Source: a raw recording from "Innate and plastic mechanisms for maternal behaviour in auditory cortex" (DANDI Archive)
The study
Isolated mouse pups emit ultrasonic distress calls, and virgin females can learn to retrieve pups while co-housed with a mother and litter. The authors imaged calcium in excitatory or inhibitory neurons of female auditory cortex during pure tones, recorded pup calls and tempo-morphed calls, to ask how much call sensitivity is innate and how experience and oxytocin shape it.

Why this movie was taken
The collection compares sound responses across animals and experience. This is mouse EV38 (C57BL/6), a co-housed, pup-experienced virgin; left auditory cortex, in vivo two-photon imaging of excitatory neurons. One grey panel: a cell brightens as calcium rises with firing. The indicator is not named. Pure tones in half-octave steps were played, but sound times are not stored, so no brightening can be tied to a particular tone. The clip has 232 frames, 0.256 s apart (0 to 59.14 s), from raw frames 871-1104 of 1450. A centred 3-frame running mean (0.8 s) blurs fast changes; 0.6 px smoothing, fixed contrast, gamma 0.7, enlarged 1.5-fold. Motion and bleaching are uncorrected; scale is not recorded; the picture may be rotated or mirrored. The excerpt was not chosen for its content.

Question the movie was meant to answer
Which excitatory neurons, if any, change brightness during the tone session, when, and are changes shared between cells?

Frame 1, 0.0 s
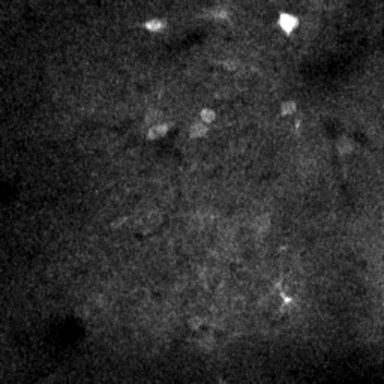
The excitatory neurons here belong to a local auditory cortical network. In other work, such cells receive tone-driven input from the auditory thalamus and from neighbouring neurons, while inhibitory cells, not imaged here, keep their firing brief and sparse. When a neuron spikes, calcium enters through voltage-gated channels, binds the indicator and brightens the cell; pumps and exchangers then clear it over roughly a second. The session probes which cells tones recruit in this pup-experienced virgin, and whether they are recruited together.

At the start most of the network looks quiet: many cell bodies barely rise above the neuropil, the mesh of axons and dendrites, and a few show only a faint ring, as expected when indicator fills the cytoplasm but not the nucleus. A small group of rounded somata is moderately bright, and two compact cells are much brighter, one saturated. Their evenly filled bodies could reflect high calcium, but heavy indicator expression or nuclear filling is equally possible, and one frame cannot separate these. A small, bright, branched structure apart from them may be a dendrite or small cell crossing the focal plane. The dark, unlabelled patches are probably blood vessels, or their shadows. Only changes over time will reveal firing.

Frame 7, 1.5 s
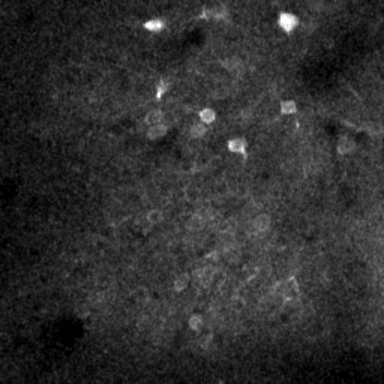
Several of these neurons probably start firing within about a second of each other. The clearest is one neuron, indistinguishable from neuropil until 0.8 s, that brightens steeply from 1.0 to 1.5 s with a short process, probably a proximal dendrite. The upper cell of the touching pair near the centre and the angular soma toward the right-hand vessel dim until about 1.0 s, then both climb by 1.5 s. The elongated top-left cell peaks near 1.0 s, when one of two touching somata at the bottom has roughly doubled in brightness. The cells keep their places while these change, so calcium entry fits better than movement of the focal plane, although a slight depth change could still sharpen the rims seen in a few somata.

Other parts of the network clear calcium meanwhile. The bright branched structure loses most of its brightness where it lies, as pumps and exchangers would produce, and the lower cell of the left pair dims steadily. A small process beside that pair lights from about 0.3–0.5 s and is still bright. Firing is therefore spread over scattered cells rather than shared by all of them, and fading in place would confirm it.

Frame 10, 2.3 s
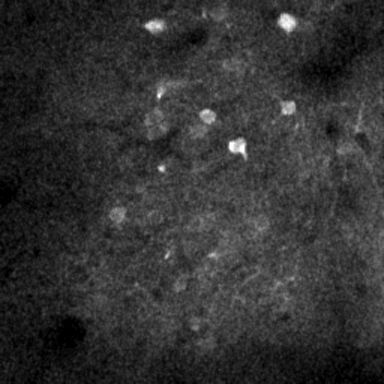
The burst of calcium entry now widens across the network, with two groups following one another. The first cells reach their peak near 2.0 s: the candidate firing neuron with its process, the upper cell of the touching pair and the angular soma. Touching partners do not follow them: the pair's lower cell dims a little as the upper one flares, so the recruitment is cell-specific.

A second group comes up from about 2.0 s and is clear by 2.3 s: a round soma to the left, a compact spot below the left pair, an upright process near the right-hand vessel and a few short fragments below the centre, probably dendrites cut by the plane. They lie far apart, yet the cells between them hold their places and the steady ring-shaped soma right of centre does not change, so arrival in the focal plane explains them poorly. Near-simultaneous onset suggests shared input, from a tone or from ongoing cortical activity, or that one neuron owns several of the fragments. Smoothing over 0.8 s hides finer timing. The elongated top-left cell and the bottom soma are already declining.

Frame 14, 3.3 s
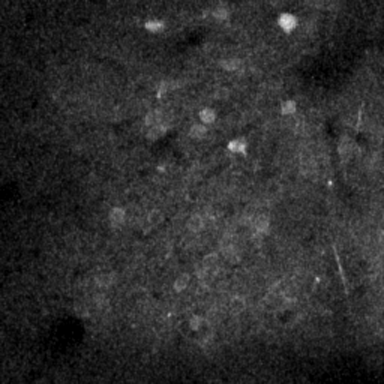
The neurons that fired are now probably clearing their calcium. The candidate firing neuron falls to about half of its peak within roughly 1.5 s, and by 3.3 s its body stays in the same place with a recognisable outline while its short process fades first. Pumps and exchangers would produce such a decline, and loss of focus would be expected to blur its neighbours too. The round soma to the left, the compact spot and the small process beside the left pair dim with it, as do the angular soma and the upper touching cell. The round soma fades faster, to half within about 0.8 s, which may mean that it fired fewer spikes.

New calcium entry appears elsewhere. A thin, straight process, probably a dendrite or axon, lights at the lower right by 2.8 s and peaks near 3.1 s, along with bright points that may be processes seen end-on. Because some structures rise while others fall within a steady set of cell outlines, the network is passing activity between cells, and nothing here requires a change of depth.

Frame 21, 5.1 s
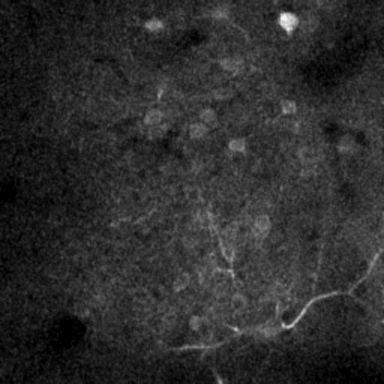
A set of thin neuronal processes, probably dendrites, fills with calcium together. None stands out at 4.1 s. By 4.6 s a long curved process and a branched one near the lower somata are faintly visible along much of their length, and both strengthen through 5.1 s as finer processes join further off. A round soma beside them barely changes, so a depth shift fits poorly. A back-propagating spike burst or a dendritic calcium spike could light a whole arbor like this. No parent soma is visible, so one neuron or several could be involved; the two main branches brighten in step, which favours one owner or a tightly shared input.

The earlier transients end meanwhile. The straight process at the lower right and the bright points fade in place by about 4.1 s, as calcium clearance predicts. The firing neuron near the centre keeps its outline and has dimmed to about a quarter of its peak, so it passes the test of decay in place. The upper cell of the touching pair loses most of its brightness while its partner falls much less, a cell-specific decay. The test now is whether the arbor also fades in place while its neighbours stay sharp.

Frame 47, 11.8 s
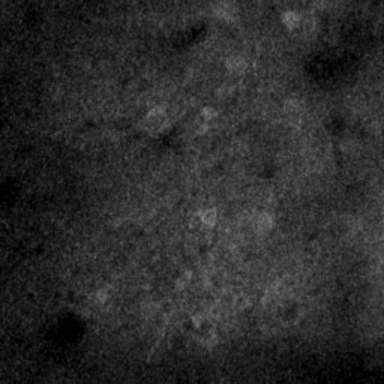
The arbor passes the test set earlier: it fades in place while nearby somata stay outlined, so calcium clearance is the best reading. The branched process is gone by 6.1 s. The thicker curved one dims along its length and has nearly vanished by 7.4 s, perhaps because it held more calcium or was still being driven.

A different branched process at the lower right, probably another dendrite, is bright at 8.4 s together with a straight process below the angular cell, and fades without changing shape through 9.5 and 10.8 s. Activity therefore comes in brief events in separate arbors, not as one network-wide wave. A top-edge neuron with its processes brightens at 7.4 and again near 10.8 s, as does the upper cell of the touching pair while its partner does not. A bottom soma also flares briefly near 10.5 s. Two matches hint at shared activity but do not establish it.

From about 11.3 s the brain itself moves. By 11.8 s the whole field has begun to slide and its fine texture no longer matches, so the plane is probably cutting at a different depth. The loss of several somata and the new ring-shaped cell near the centre then say little about firing. The brightest soma had already been dimming gradually for seconds.

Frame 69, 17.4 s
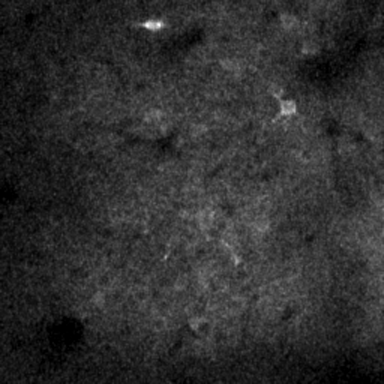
The displaced tissue returns, and within about a second several parts of the network light up, probably from near-simultaneous calcium entry. From 12 to about 16 s the brain sat shifted by roughly a quarter of a cell body and probably at another depth, so the absence of events then is not evidence of silence. The central ring-shaped cell is seen mainly during that displacement, so firing is not established there.

At 16.4 s nothing stands out. By 17.4 s the angular soma is bright with its proximal processes, the elongated top-left cell is brighter still, and two thin processes, probably dendrites, appear below the centre. Both somata are residents seen bright near the start, not new arrivals. The tissue drifts back gradually over several seconds, but these rises take only about half a second while many neighbours stay pale, so refocusing alone fits poorly, although it may help reveal the cells. Their scatter could reflect shared input, from a tone or ongoing cortical activity, though one neuron could own more than one piece. Fading in place while the field holds still would support calcium.

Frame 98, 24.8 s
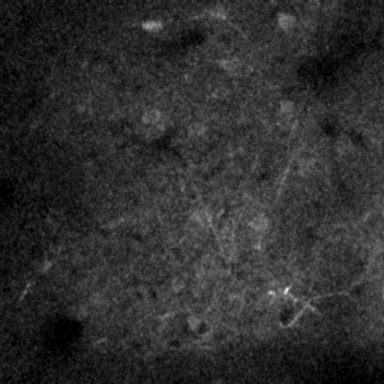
A broader burst of calcium entry now reaches thin processes across the network, and it reuses arbors already seen. By 24.8 s the lower-right branched process of 8.4 s is very bright again with the straight process below the angular cell, and the long curved arbor of 5.1 s relights around the dark patch beside it, with its faint branched part near the centre. The two arbors fired several seconds apart before, so they probably belong to different neurons that now share drive. A curved process near the top also appears. Several somata keep their outlines, so a depth shift fits poorly.

The event of 17.4 s fades as calcium clearance predicts. The angular soma loses its fine processes by about 19 s but stays bright to 20.0 s, after a small second rise. It is dim by 22.3 s, then flares again near 22.8 s with its processes and with both thin processes below the centre that accompanied it before. That repeat favours one owner or a consistent shared input over chance. The elongated top-left cell stays bright longer, to 21.0 s, so the two somata do not share one time course. A small left-hand soma with its process brightens only at 22.3 s.

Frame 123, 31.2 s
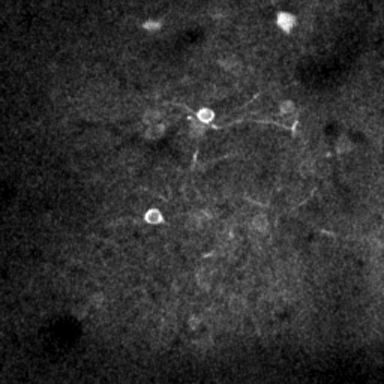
Two excitatory neurons have probably just fired strong bursts. Neither stands out at 30.2 s, yet by 31.2 s both are bright rings around dark nuclei, as expected for calcium-bound indicator in the cytoplasm. The upper one, the upper cell of the touching pair, reveals long, thin processes, probably dendrites filling with calcium. The paler left pair and the angular soma keep their places and change little, so firing fits better than a depth shift. Recruitment is selective, and the shared timing suggests common input without proving it: the upper cell had brightened earlier, at 2.0, 7.4 and 10.8 s, without a clear response from the lower one.

Other cells follow their own time courses. The lower-right arbor fades in place by 28.2 s, supporting clearance. The angular soma flares with its processes at 28.2 s and is dim by 30.2 s. The upper-right soma, dim since about 12 s, brightens several-fold between 26.4 and 27.2 s, dips, and is saturated again by 29.5 s, probably through repeated firing. Near the centre, a branched structure and a compact wedge brighten together at 26.9 and again at 30.2 s, suggesting one neuron or shared drive.

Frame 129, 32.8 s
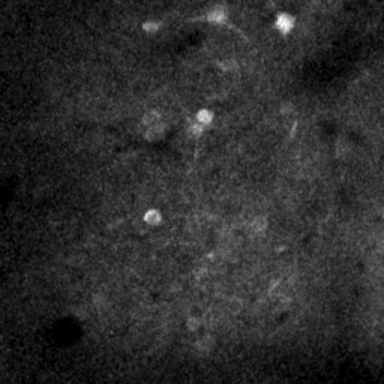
The two neurons that fired are now probably clearing calcium, dendrites before cell bodies. The upper cell's processes and several finer ones further off are clearest near 31.5 s, then fade in place and are mostly lost by 32.5 s. The long dendrite falls to half within about 0.8 s, the soma within about 1.8 s. Thin dendrites have more membrane per volume, so their pumps can empty them sooner; in mouse visual cortex, too, somatic calcium signals rise and decay more slowly than dendritic ones (PMC6974354). The lower neuron declines over the same period, so the pair share much of their time course.

The upper soma loses its dark nucleus as it fades, while the lower keeps a partly darker centre. Calcium reaching indicator inside the nucleus could do this, and the tissue is steady enough that a depth shift is less likely; saturation at the peak hides the start of the filling. The pale cell touching the upper neuron becomes clearer, and the angular soma near the far dendrite tip finishes its own decay.

A top-edge soma with two curved processes brightens from about 31.7 s as the others decline. It lies at the site that lit at 7.4 and 10.8 s, so the same neuron is firing again. The upper-right soma stays bright.

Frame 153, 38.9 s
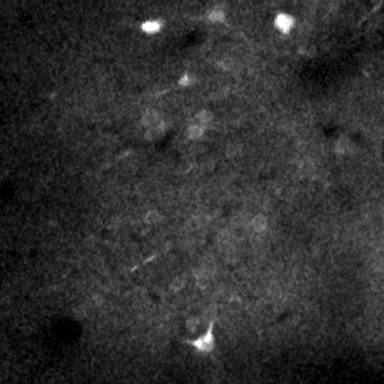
The two neurons that had been clearing calcium probably fire together again, in a wider event that strengthens the case for shared drive. Both brighten at 34.8 s and peak near 35.1 s, the upper one with its fine dendrites. A soma tucked against the right-hand vessel flares about 0.3 s later, and the lower cell of the left pair rises as well. The pale cell touching the upper neuron also brightens, peaks again at 36.6 s and then outlasts it, so it probably fires its own burst. The upper neuron's nucleus fills again as the burst decays, while the lower one's stays partly dark. Calcium may enter the nucleus, though in cultured hippocampal neurons it crossed the nuclear envelope without measurable delay (PMC1950097). A thin process below the lower neuron also lights at 34.8 s, but returns at 38.9 s without the pair, so it probably belongs to another cell.

Activity then moves elsewhere. The upper-right soma saturates again by 37.5 s. A bottom soma, faint at 36.9 s, flares with its proximal dendrites at 37.9 s and is brighter by 38.9 s, while the pale cell touching it hardly changes: selective firing. The elongated top-left cell climbs over several seconds, suggesting repeated spiking. One short dendrite is bright only at 35.8 s.

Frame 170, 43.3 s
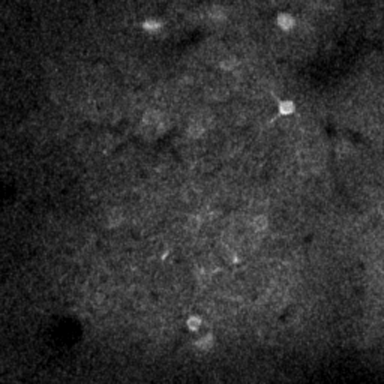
The network probably clears one set of calcium transients, stays nearly quiet for two to three seconds, then recruits different cells. The bottom neuron dims in place from 39.7 s. Its proximal dendrites are mostly lost by 41.7 s while the soma stays faintly visible at 43.3 s, again fitting faster clearance in thin processes. The elongated top-left cell fades sharply by 41.0 s, whereas the upper-right soma declines more slowly, to less than half by 43.3 s. One transient would hardly last this long, so repeated firing is likely; because this cell was dim from 18 to 26 s, a permanently high baseline is a weaker explanation.

By 43.3 s the angular cell, invisible at 42.5 s, flares with two proximal dendrites. The same two short fragments below the centre that lit with it at 17.4 and 22.8 s light again, so they probably share its input or belong to it. The pale cell touching the bottom neuron also becomes a bright ring while that neighbour keeps fading: adjacent cells firing at different times. The tissue is steady here, so a depth shift need not be invoked, and the shared onset suggests common input to at least some of these cells.

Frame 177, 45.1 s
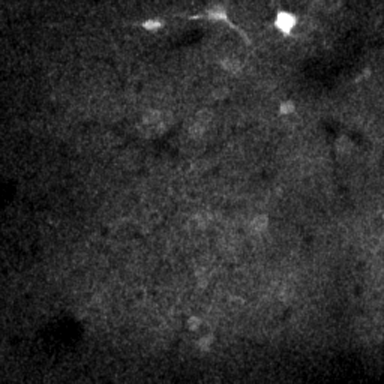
Activity passes from the angular neuron to cells along the top edge, probably as a new set of bursts. The upper-right soma brightens from about 43.8 s and saturates by 44.5 s, when a long, thin process, probably a dendrite, runs from its side toward a pale neighbour. By 45.1 s that process is nearly lost while the soma stays saturated, again fitting faster clearance in thin processes. This burst shows that heavy expression alone cannot explain the cell's brightness, although a raised baseline may still contribute.

The top-edge soma seen at 31.7 s is recruited again: a streak at its site appears by 43.8 s, and its curved processes are clearest by 45.1 s. The elongated top-left cell brightens late too. These staggered rises could reflect shared drive with different burst timing, or successive inputs.

The angular neuron peaks near 43.5 s and loses its processes by 44.5 s while its soma dims in place. The bottom ring-shaped cell and the central fragments fade as well, consistent with calcium clearance.

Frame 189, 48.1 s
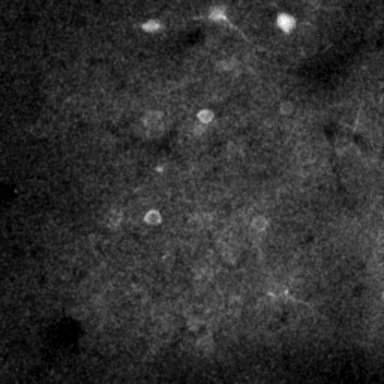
Two separated excitatory neurons, the pair that fired at 31.2 and 34.8 s, fire together again, further strengthening the case for shared drive. Both are inconspicuous at 45.6 s and bright rings by 46.1 s. A long, arching process beside the upper neuron, probably its dendrite, lights with it and is nearly gone by 47.1 s, while the soma stays bright to 48.1 s; the pale cell touching it changes less. The lower neuron dips at 47.1 s and rebrightens by 48.1 s as a sharp ring, probably a second burst, so shared onset does not mean identical firing.

The lower-right branched dendrite and a straight process reaching the arch's far end follow at 46.6 s. These two also lit together at 8.4 and 24.8 s without the pair, so they probably belong to another neuron. Both fade in place, with only a remnant of the branched one left at 48.1 s, as clearance predicts. At 48.1 s the compact spot, the round left-hand soma and the upright process near the right-hand vessel, which rose together at 2.3 s, start to appear again.

The earlier bursts wind down: the angular soma becomes a faint ring, the top-edge neuron's processes thin, and the upper-right soma finally drops below saturation.

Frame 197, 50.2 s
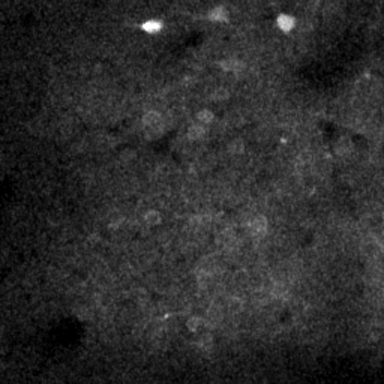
A set of separated structures that lit together at 2.3 s is recruited again, the best sign so far of a repeating group. The round left-hand soma, the compact spot and the upright process near the right-hand vessel rise from 48.1 s, peak between about 48.4 and 48.7 s and are largely gone by 49.9 s. They lie far apart and keep their places, so shared input is more likely than one cell or a depth change, although a neuron outside the plane could own the spot and the process.

The pair that fired together is clearing calcium. The lower neuron dims steeply between 48.4 and 48.9 s and then slowly, staying in place as a faint ring. The upper one declines more gradually, until the pale cell touching it is almost as bright. The lower nucleus stays dark, so nuclear filling is not a consistent feature of its decay.

A different neuron then begins a strong burst: the elongated top-left cell dims until about 49 s and saturates by 49.9 s with a short process. Its top-edge neighbour meanwhile loses its curved processes and its soma fades, so these two do not share this burst. A short process beside the bottom neuron appears at 49.2 s and shrinks to a point by 50.2 s while that soma changes little, so another cell may own it.

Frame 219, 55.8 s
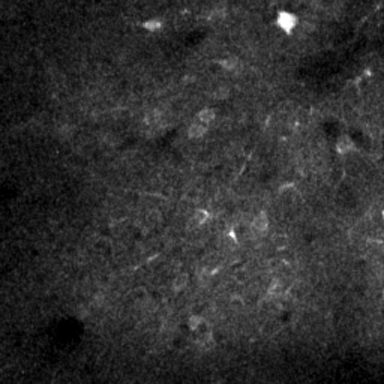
The network stays fairly quiet for about three seconds, then calcium probably enters scattered dendrites across much of it, a broad but thin recruitment. A few processes are faintly visible at 54.0 s; by 54.8 s many short ones stand out, and more join by 55.8 s. The steady ring-shaped soma right of centre keeps its place and the tissue is still, so a depth shift fits poorly. The fragments are probably dendrites cut by the plane. Several are familiar: the lower-right branches light again near 54.4 s, and the central wedge and branched structure that flared together at 26.9 and 30.2 s flare together once more. Shared input, from a tone or ongoing cortical activity, could drive them, but their timing is staggered: a compact spot toward the right-hand vessel and the lower-right branches peak near 54.4–55 s, while the central wedge is brightest about a second later. By then the soma tucked against that vessel, seen at 35.3 s, begins to rise with its processes; the angular cell stays dark.

Somata follow separate courses. The upper-right neuron saturates again after the elongated top-left cell clears its calcium. The pair's lower neuron brightens weakly at 51.2 s without its partner flaring. The process beside the bottom neuron returns at 53.0 s.

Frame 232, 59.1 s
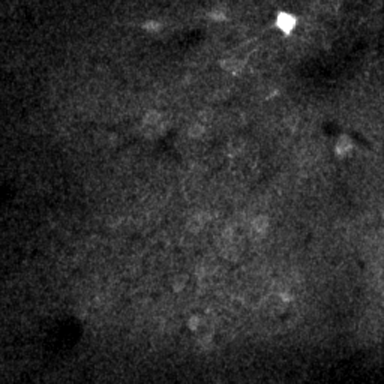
The widespread dendritic event peaks near 56.3 s and is then probably cleared. Most fine processes fade in place and are gone by 57.3 s, while the central wedge lingers as a faint remnant to 58.1 s. The ring-shaped soma right of centre stays put, which favours calcium clearance over a focal shift. The soma tucked against the right-hand vessel and one of the touching bottom somata flare together at 56.3 s. The vessel-side cell peaks near 56.8 s; its dendrites are largely lost by 57.3 s while its soma dims slowly, once more emptying thin processes first. The angular cell does not take part. The bottom soma fired at 43.3 s without the vessel-side cell, so their partnership is not fixed.

Activity then reaches the top edge: the neuron with curved processes lights at 58.1 s, and the upper-right soma saturates by 59.1 s as its long process toward the pale cell reappears. A small structure at the lower right, bright at the very start and dim since about 2 s apart from brief flickers, also brightens again. At 43–45 s the bottom soma likewise fired before the upper-right cell, but two occurrences could be chance.

Across the clip, neurons probably fire in selective, partly shared bursts; without sound times, none can be attributed to tones.

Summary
Excitatory neurons of auditory cortex fire when synaptic input depolarizes them; calcium enters with spikes, brightens the indicator and is then pumped out. Here, sparse, selective bursts of a few seconds probably occur against a mostly quiet network. The first is among the broadest: several somata and scattered processes light at 1.0–2.6 s. A dendritic arbor lights at 4.6–5.1 s and fades in place by 7.4 s. The angular neuron and the elongated top-left cell brighten at 17.4 s, and two arbors together at 24.8 s. Two separated neurons fire together at 31.2, 34.8 and 46.1 s; the bottom neuron follows at 37.9 s, the angular cell at 43.3 s and top-edge cells by 45.1 s. Scattered dendrites peak around 54.4–56.3 s, with a vessel-side soma. Dendrites usually fade before somata, fitting faster clearance, though thin processes also sink into background sooner.

The brain clearly moves once, from about 11.3 to 17 s, by roughly a quarter of a cell body and probably in depth. Changes then cannot be read as firing. Otherwise the cells hold their places.

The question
Partly answered. Several neurons clearly change brightness: the pair (31.2, 34.8 and 46.1 s), the bottom neuron (37.9–38.9 s), the angular neuron (2.0, 17.4, 22.8, 28.2 and 43.3 s), the vessel-side soma (35.3 and 56.3 s), and the elongated, top-edge and upper-right cells repeatedly. Some changes are shared, most convincingly in the pair (correlation 0.86, against about 0.13 for the 95th percentile of time-shifted traces). Others are private: the touching bottom somata flare at different times, and the network never brightens as a whole. The movie cannot show whether tones caused any event, because sound times are missing. Smoothing, saturation and uncorrected motion also limit onset times and synchrony estimates.

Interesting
1. The co-firing pair is not locked together. The upper neuron brightens at 2.0, 7.4 and 10.8 s without a clear response from the lower, which rises weakly alone at 51.2 s. In another recording of the same field, during morphed calls (rec_15980570), both cells flare but their correlation is only 0.23, within the range of shifted traces. Partly shared, state- or stimulus-dependent input is plausible; confidence moderate. Test by comparing shuffled correlations over whole recordings, aligned to sounds.

2. Groups recur. A round soma, a compact spot and an upright process light together at 2.3 and 48.5 s; the angular soma lights with two fragments at 17.7, 22.9 and 43.3 s. Two arbors without visible somata fire separately at 5.1 and 8.4 s, then together at 24.8 s. Shared input or common ownership could explain this. Out-of-plane somata are likely parents: in visual cortex layer 5, only 1.4% of tuft events lacked a somatic event (PMC6974354). Multi-plane imaging with sparse labelling would trace ownership.

3. The upper-right soma often saturates, with an evenly filled body, yet is dim at 18–26 s and nearly dark for seconds in the morphed-call recording. Its brightness therefore mostly reflects activity that comes and goes, probably long or repeated bursts; high indicator expression may add. Unsaturated traces and targeted electrical recording could distinguish these.

